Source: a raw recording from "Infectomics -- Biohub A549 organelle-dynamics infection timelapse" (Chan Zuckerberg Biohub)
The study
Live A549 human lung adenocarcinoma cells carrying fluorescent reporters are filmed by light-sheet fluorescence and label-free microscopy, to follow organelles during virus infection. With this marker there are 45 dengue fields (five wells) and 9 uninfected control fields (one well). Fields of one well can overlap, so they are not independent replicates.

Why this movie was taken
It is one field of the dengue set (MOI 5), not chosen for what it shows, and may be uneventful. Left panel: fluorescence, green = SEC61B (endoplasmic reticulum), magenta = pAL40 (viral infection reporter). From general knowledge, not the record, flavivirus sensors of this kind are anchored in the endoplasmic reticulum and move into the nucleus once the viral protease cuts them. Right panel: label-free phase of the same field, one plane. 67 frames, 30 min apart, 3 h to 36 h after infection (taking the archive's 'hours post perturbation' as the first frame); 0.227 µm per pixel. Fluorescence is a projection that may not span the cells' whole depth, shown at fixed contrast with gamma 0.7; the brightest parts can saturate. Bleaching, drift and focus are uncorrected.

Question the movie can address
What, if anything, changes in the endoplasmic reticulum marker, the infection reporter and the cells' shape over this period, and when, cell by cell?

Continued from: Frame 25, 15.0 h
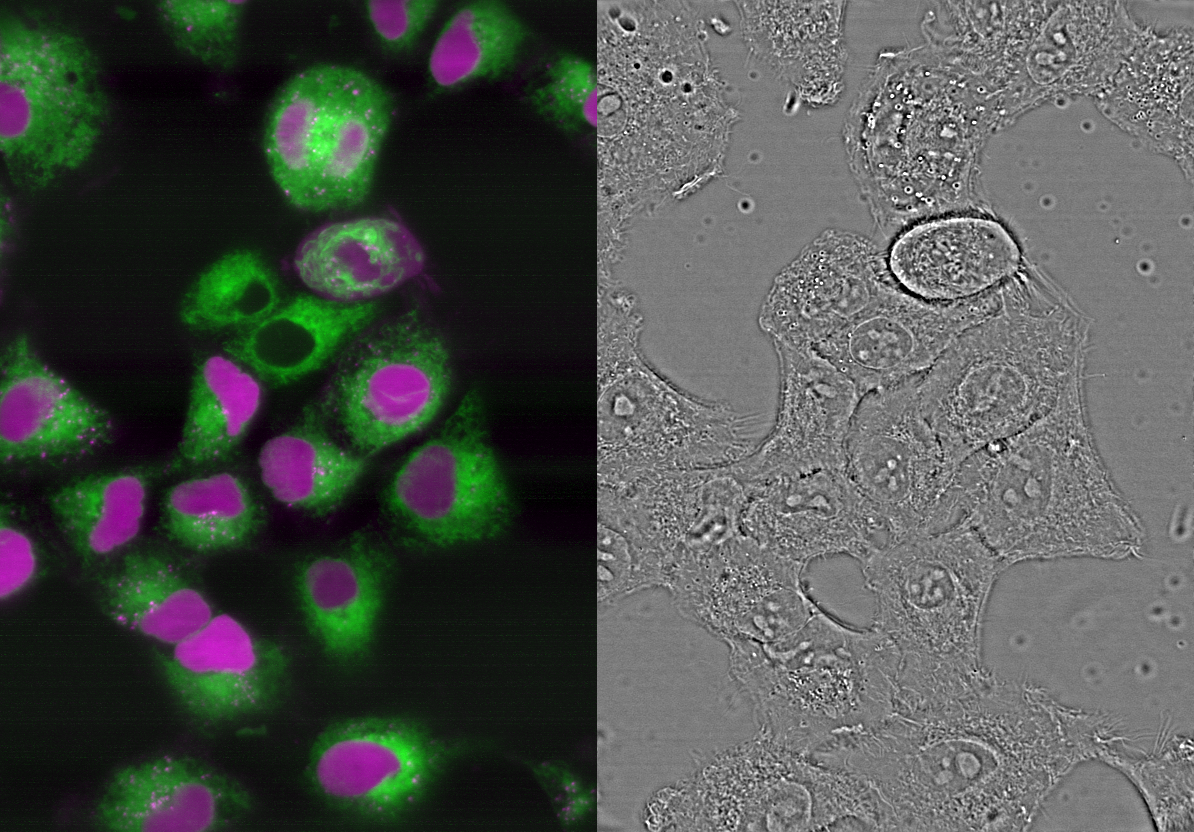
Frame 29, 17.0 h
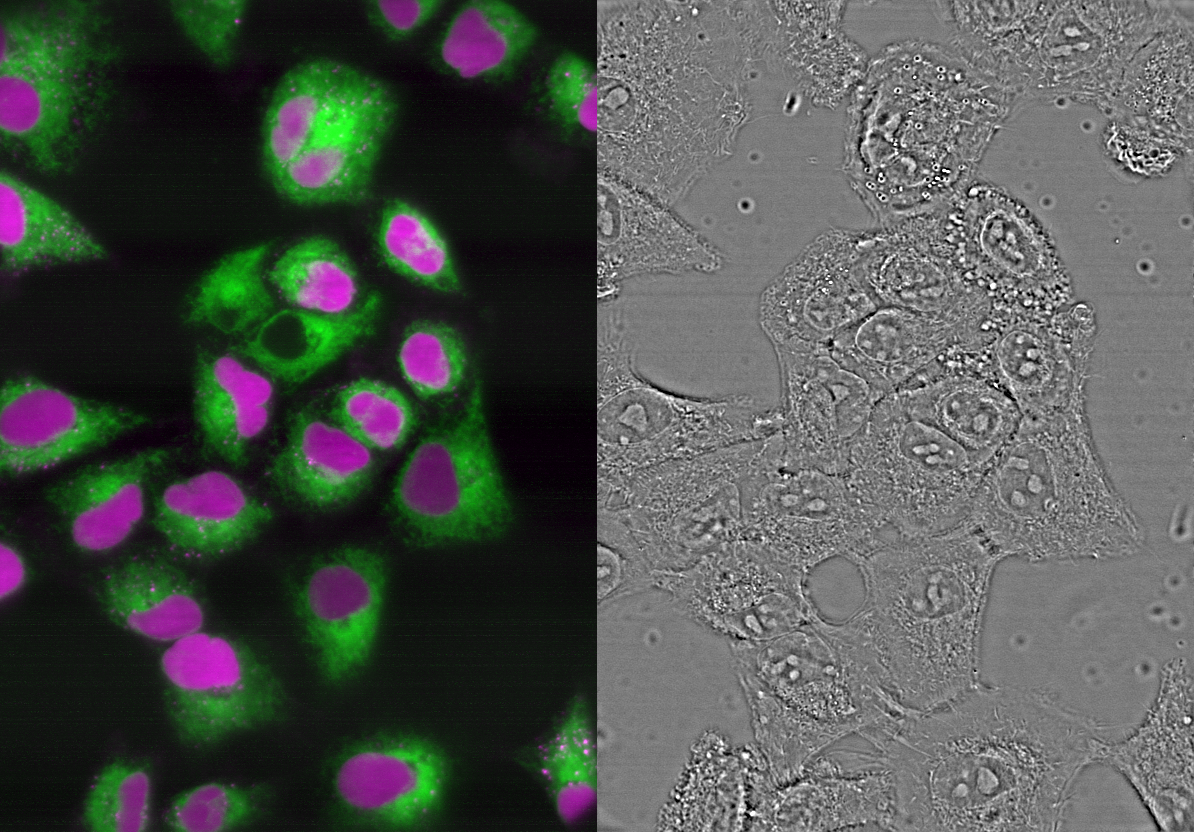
Sensor-switched cells keep passing through mitosis, so viral protease activity still has not stopped division here. The cell beneath the paired-nucleus cell yields two daughters by 15.5 h. The right-hand cluster cell, its nuclear envelope folded at 15.0 h, rounds by 15.5 h, which strengthens the view that such folds precede mitosis. Its daughters separate by 16.0 h and have strong nuclear pAL40 again by 16.5 h. A bottom-edge cell rounds by 16.0 h and has two pAL40-positive daughters by 17.0 h.

While the right-hand daughters bleb, pAL40 fills their margins beyond the SEC61B-rich ER, as expected of a soluble fragment released from the membrane. After division it returns to nuclei, probably by import. The upper-right daughter of the earlier division stays ringed by small peripheral blebs at 17.0 h, later than post-mitotic blebbing usually lasts.

Nuclear pAL40 also rises modestly in the paired-nucleus cell, with SEC61B still dense between its nuclei. The compact low-pAL40 sisters keep dark nuclei and remain uninformative. The cell below the cluster and its dim right-hand sister level off at about four times their starting nuclear signal with almost none left over their ER, a complete but faint switch.

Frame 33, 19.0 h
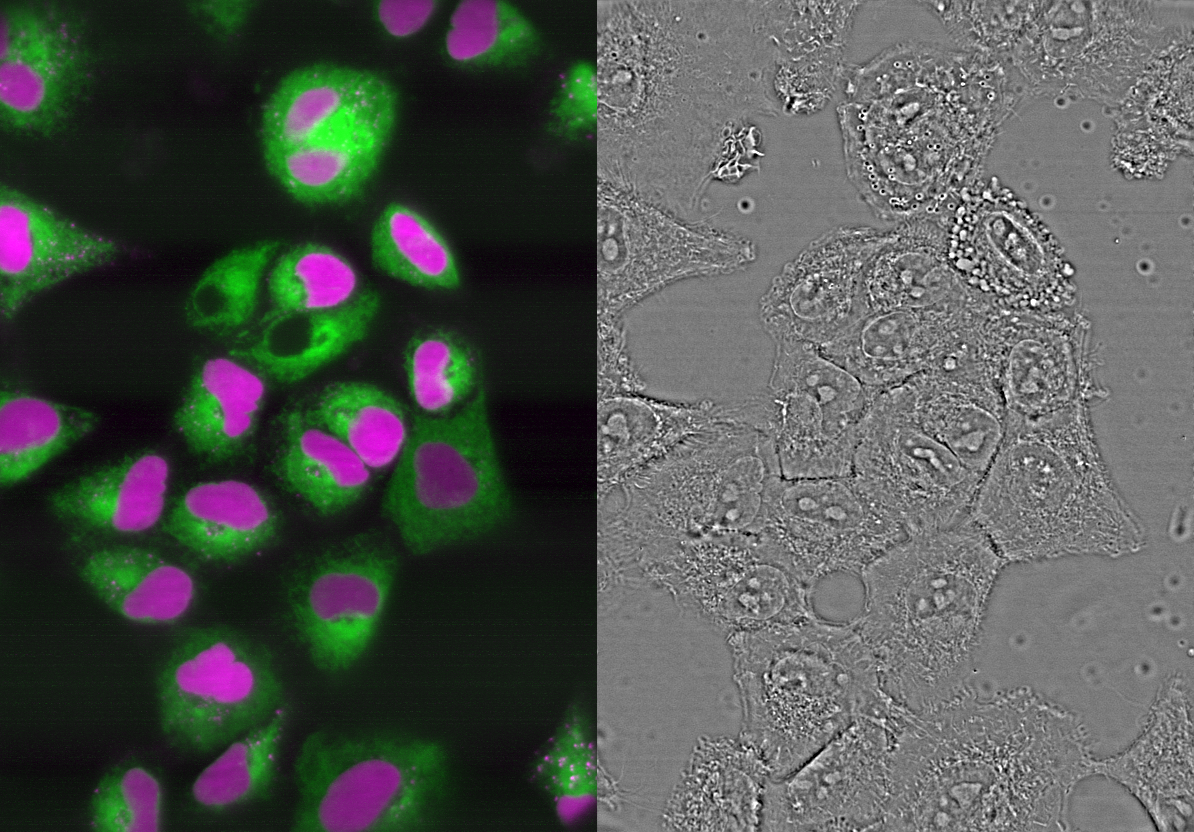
Several cells hold a dense ER mass against one indented side of the nucleus, but this arrangement is not new. In the uppermost strongly switched cluster cell, SEC61B concentrates at a concave nuclear face that is sharply defined by 18.0 h and persists; neighbours show similar masses. At 3–12 h, the two stacked upper cells, mothers of several of these cells, carried the same ER-filled notches before their sensor switched, and uninfected A549 cells show them too. Crowding around the centrosome and Golgi is therefore the simpler reading. Dengue does raise perinuclear ER signal in other reporter-expressing cells (PMC9640912), so infection may add to these masses, but their shape alone does not show it.

The cell below the cluster, switched but dim, has the same cupped nucleus. One compact low-pAL40 sister forms a SEC61B loop beside its dark nucleus by 19.0 h; unreported infection or ordinary variation could explain it. The paired nuclei stay apart with SEC61B between them.

No cell visibly divides. The peripheral blebs ringing the upper-right switched cell since its division enlarge by 19.0 h instead of settling, possibly stress, while its nucleus stays intact.

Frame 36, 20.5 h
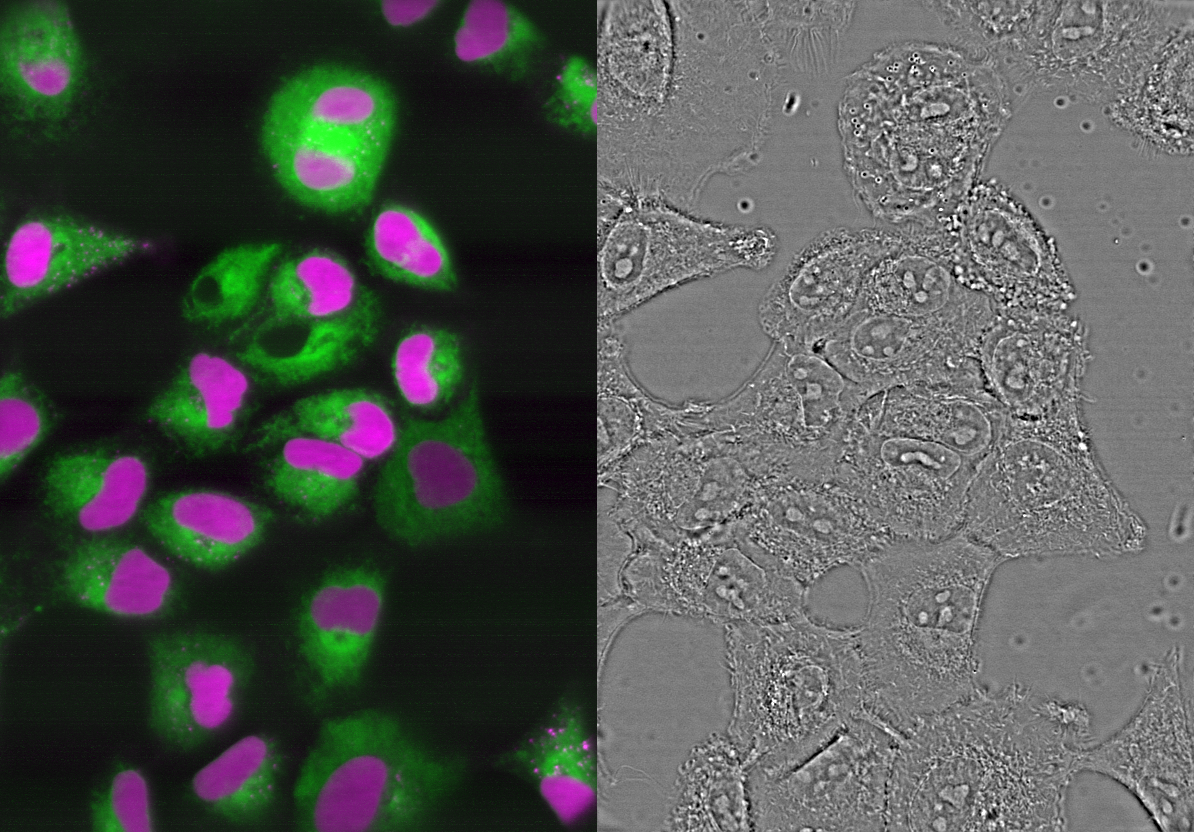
The perinuclear ER masses persist and one more forms, slowly and without further division. In the upper right member of the central switched pair, the nucleus is round until about 19.5 h, then dents on its ER side and is clearly notched by 20.5 h. Several of these masses are not solid: a small SEC61B-poor pocket, in places holding pAL40 puncta, lies beside the nuclear face. That is how a centrosome with Golgi and lysosomes might look as it displaces ER, so ordinary crowding there gains weight, though viral membranes elsewhere in the mass cannot be excluded. The low-pAL40 sister's SEC61B loop also persists beside its still-dark nucleus, so it is not a momentary fold.

The blebbing upper-right cell begins to recover: its blebs shrink by 20.5 h, although small ones still ring it, and its nucleus stays strongly pAL40-positive. Its stress was therefore not the onset of rapid death. The cell below the cluster continues to gain nuclear pAL40 slowly. Its dim right-hand sister holds a clearly nuclear signal with almost none over the ER, and its SEC61B has fallen by about half since 16.5 h as it spreads thin.

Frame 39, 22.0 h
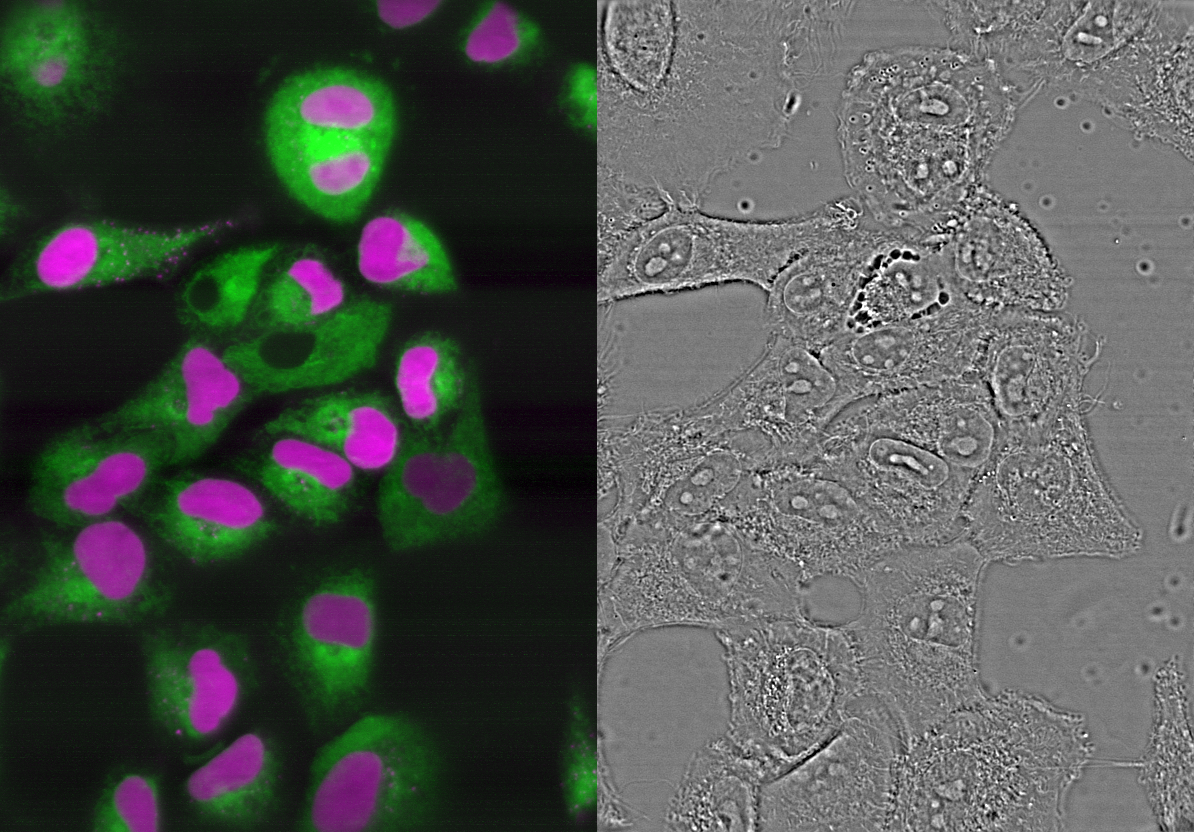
The uppermost strongly switched cluster cell is the first here to show possible serious stress. It looks ordinary in phase at 21.0 h, gains dark, beaded blebs or vesicles on one side by 21.5 h, and is ringed by them at 22.0 h as its nucleus narrows. This suggests cortical contraction, perhaps early death. Its nucleus still holds pAL40 and is not fragmented, however, and the earlier blebbing cell recovered, so death is unproven.

Some ER changes prove reversible. The low-pAL40 sister's SEC61B loop disperses into a more even network by 21.5 h as the cell spreads, its nucleus still dark, so the loop probably reflected cell shape more than fixed viral remodelling. The central pair's upper right nucleus loses most of its notch, although the SEC61B-poor pocket beside it persists with puncta. In contrast, the paired nuclei flatten against the dense ER between them, consistent with that mass pressing on both.

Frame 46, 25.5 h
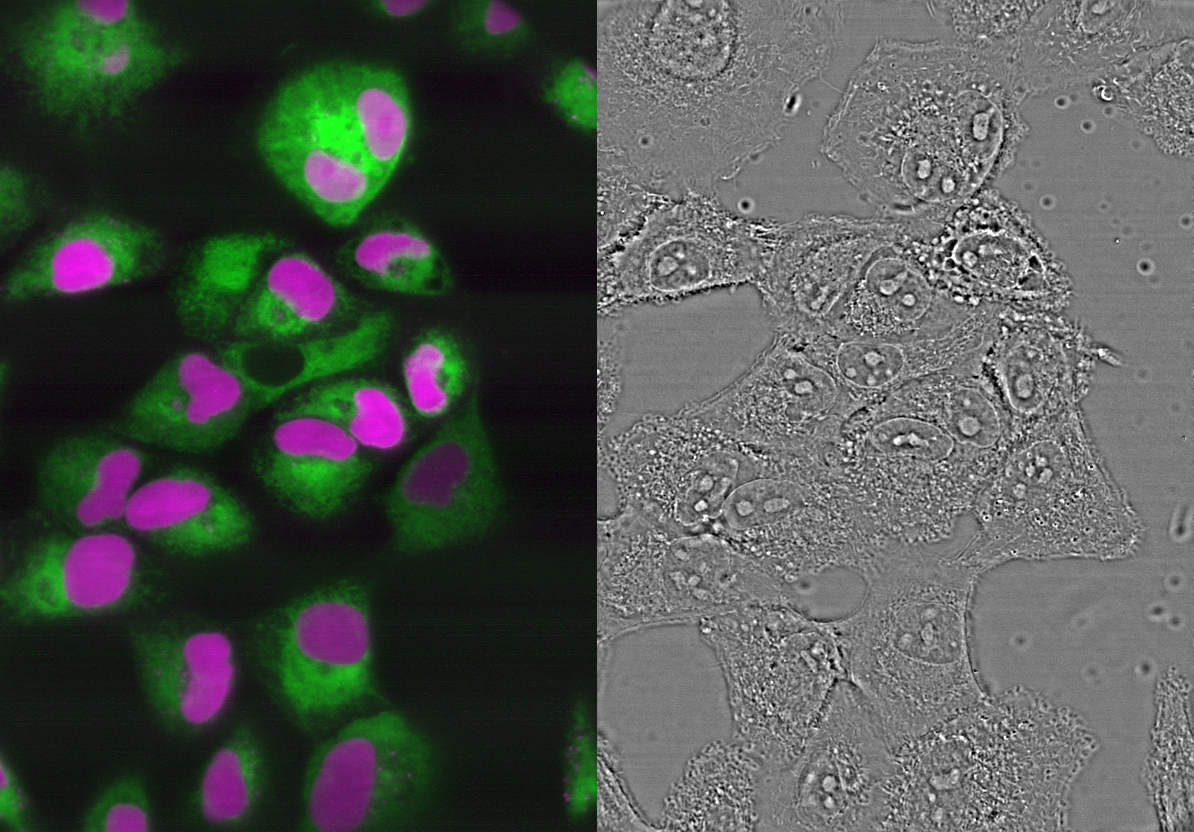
The uppermost switched cluster cell recovers, so its stress was not early death. Its blebs or vesicles swell into large compartments edged by thin SEC61B strands by 24.0 h, then shrink and are largely gone by 25.5 h, leaving a broad nucleus with clear nucleoli and strong pAL40. Resealing and retraction of the actin cortex, or fluid loss, could explain this. The upper-right cell that recovered earlier now becomes rough-edged and compact again, its nucleus narrowed, so stress can probably recur.

Perinuclear ER masses keep shaping nuclei in switched cells. The lobed nucleus at the cluster's left becomes notched around a SEC61B-poor pocket, and the far-right curved nucleus contracts around its mass by 25.5 h. The paired nuclei instead swing toward one edge as their cell spreads, so that arrangement is not rigid.

One low-pAL40 sister loses its dark SEC61B-bounded nuclear outline, but phase still shows a nucleus, so overlying ER or altered depth is likelier than mitosis. The dim right-hand cell keeps its faint nuclear pAL40, now weaker along with its SEC61B, as expected if the cell is thinning or making less of both. No cell visibly divides.

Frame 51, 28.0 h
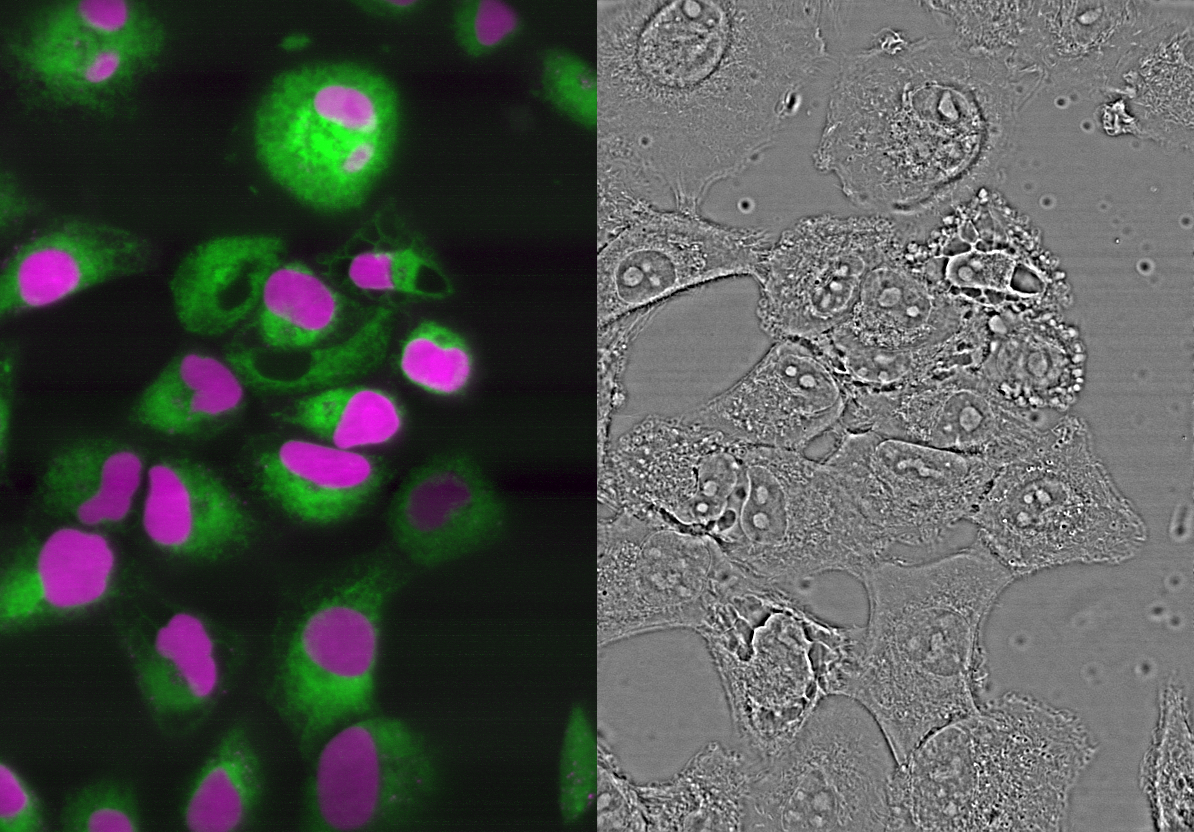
Stress deepens in three switched cells, and the upper-right one, which had recovered before, is worst affected. Its SEC61B-edged, dark compartments enlarge from 26.0 h until thin strands partition much of the cell and the nucleus is squeezed into a small block. Swollen ER would look like this, as in the ER-derived vacuolation reported for related Zika virus (PMC6971992), but ER stretched around endocytic vacuoles would too. The lower-left cell forms similar, milder compartments from 26.0 h. The far-right cell rounds and blebs by 26.5 h; pAL40 stays confined to its compact nucleus, so this is contraction rather than mitosis, and rounding alone could brighten it. None has yet lysed or fragmented its nucleus. By 28.0 h small dark compartments also line the other low-pAL40 sister and the lobed-nucleus cell at the cluster's left.

The first low-pAL40 sister regains its dark, SEC61B-rimmed nucleus by 28.0 h, supporting overlying ER or altered depth as the earlier explanation. In the paired-nucleus cell, one nucleus shows a shrinking pAL40 area from 27.5 h as the dense ER between them disperses; being covered or tilted is likelier than true shrinkage. The dim right-hand cell stays flat, with its faint but nuclear pAL40.

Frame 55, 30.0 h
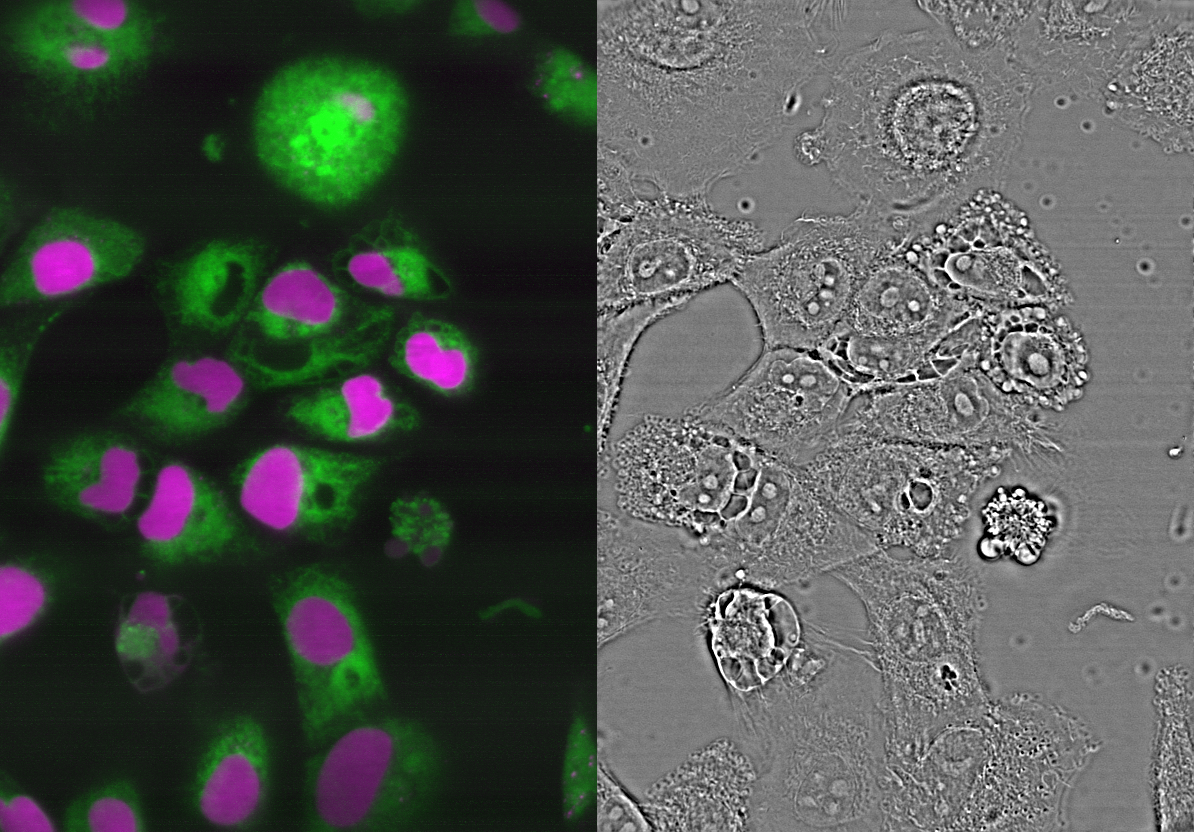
Cells now begin to die, and two do so differently. The dim right-hand cell is flat with clear nucleoli at 29.0 h, then by 29.5 h has contracted into a blebbing body. By 30.0 h it is a granular remnant with rounded buds holding weak pAL40, and such abrupt collapse resembles apoptosis. Its sensor had switched by about 10.5 h, faintly because its mother, the second cell to divide, carried little pAL40; death thus follows reported cleavage by about 19 h. Signals from neighbours or unrelated death remain possible.

The vacuolated lower-left cell keeps pAL40 in its nucleus until 29.5 h, then rounds by 30.0 h. Nuclear pAL40 drops sharply, faint signal spreads around it and SEC61B collapses into a clump. The soluble sensor fragment has probably leaked through failing nuclear and plasma membranes, making a lytic end plausible.

Vacuolation spreads: the lower central switched cell gains a SEC61B-poor compartment from 29.0 h, the far-right cell develops them too, and those in one low-pAL40 sister and the lobed-nucleus cell at the cluster's left enlarge. The paired nuclei's pAL40 fades beneath dense SEC61B, probably covered by ER.

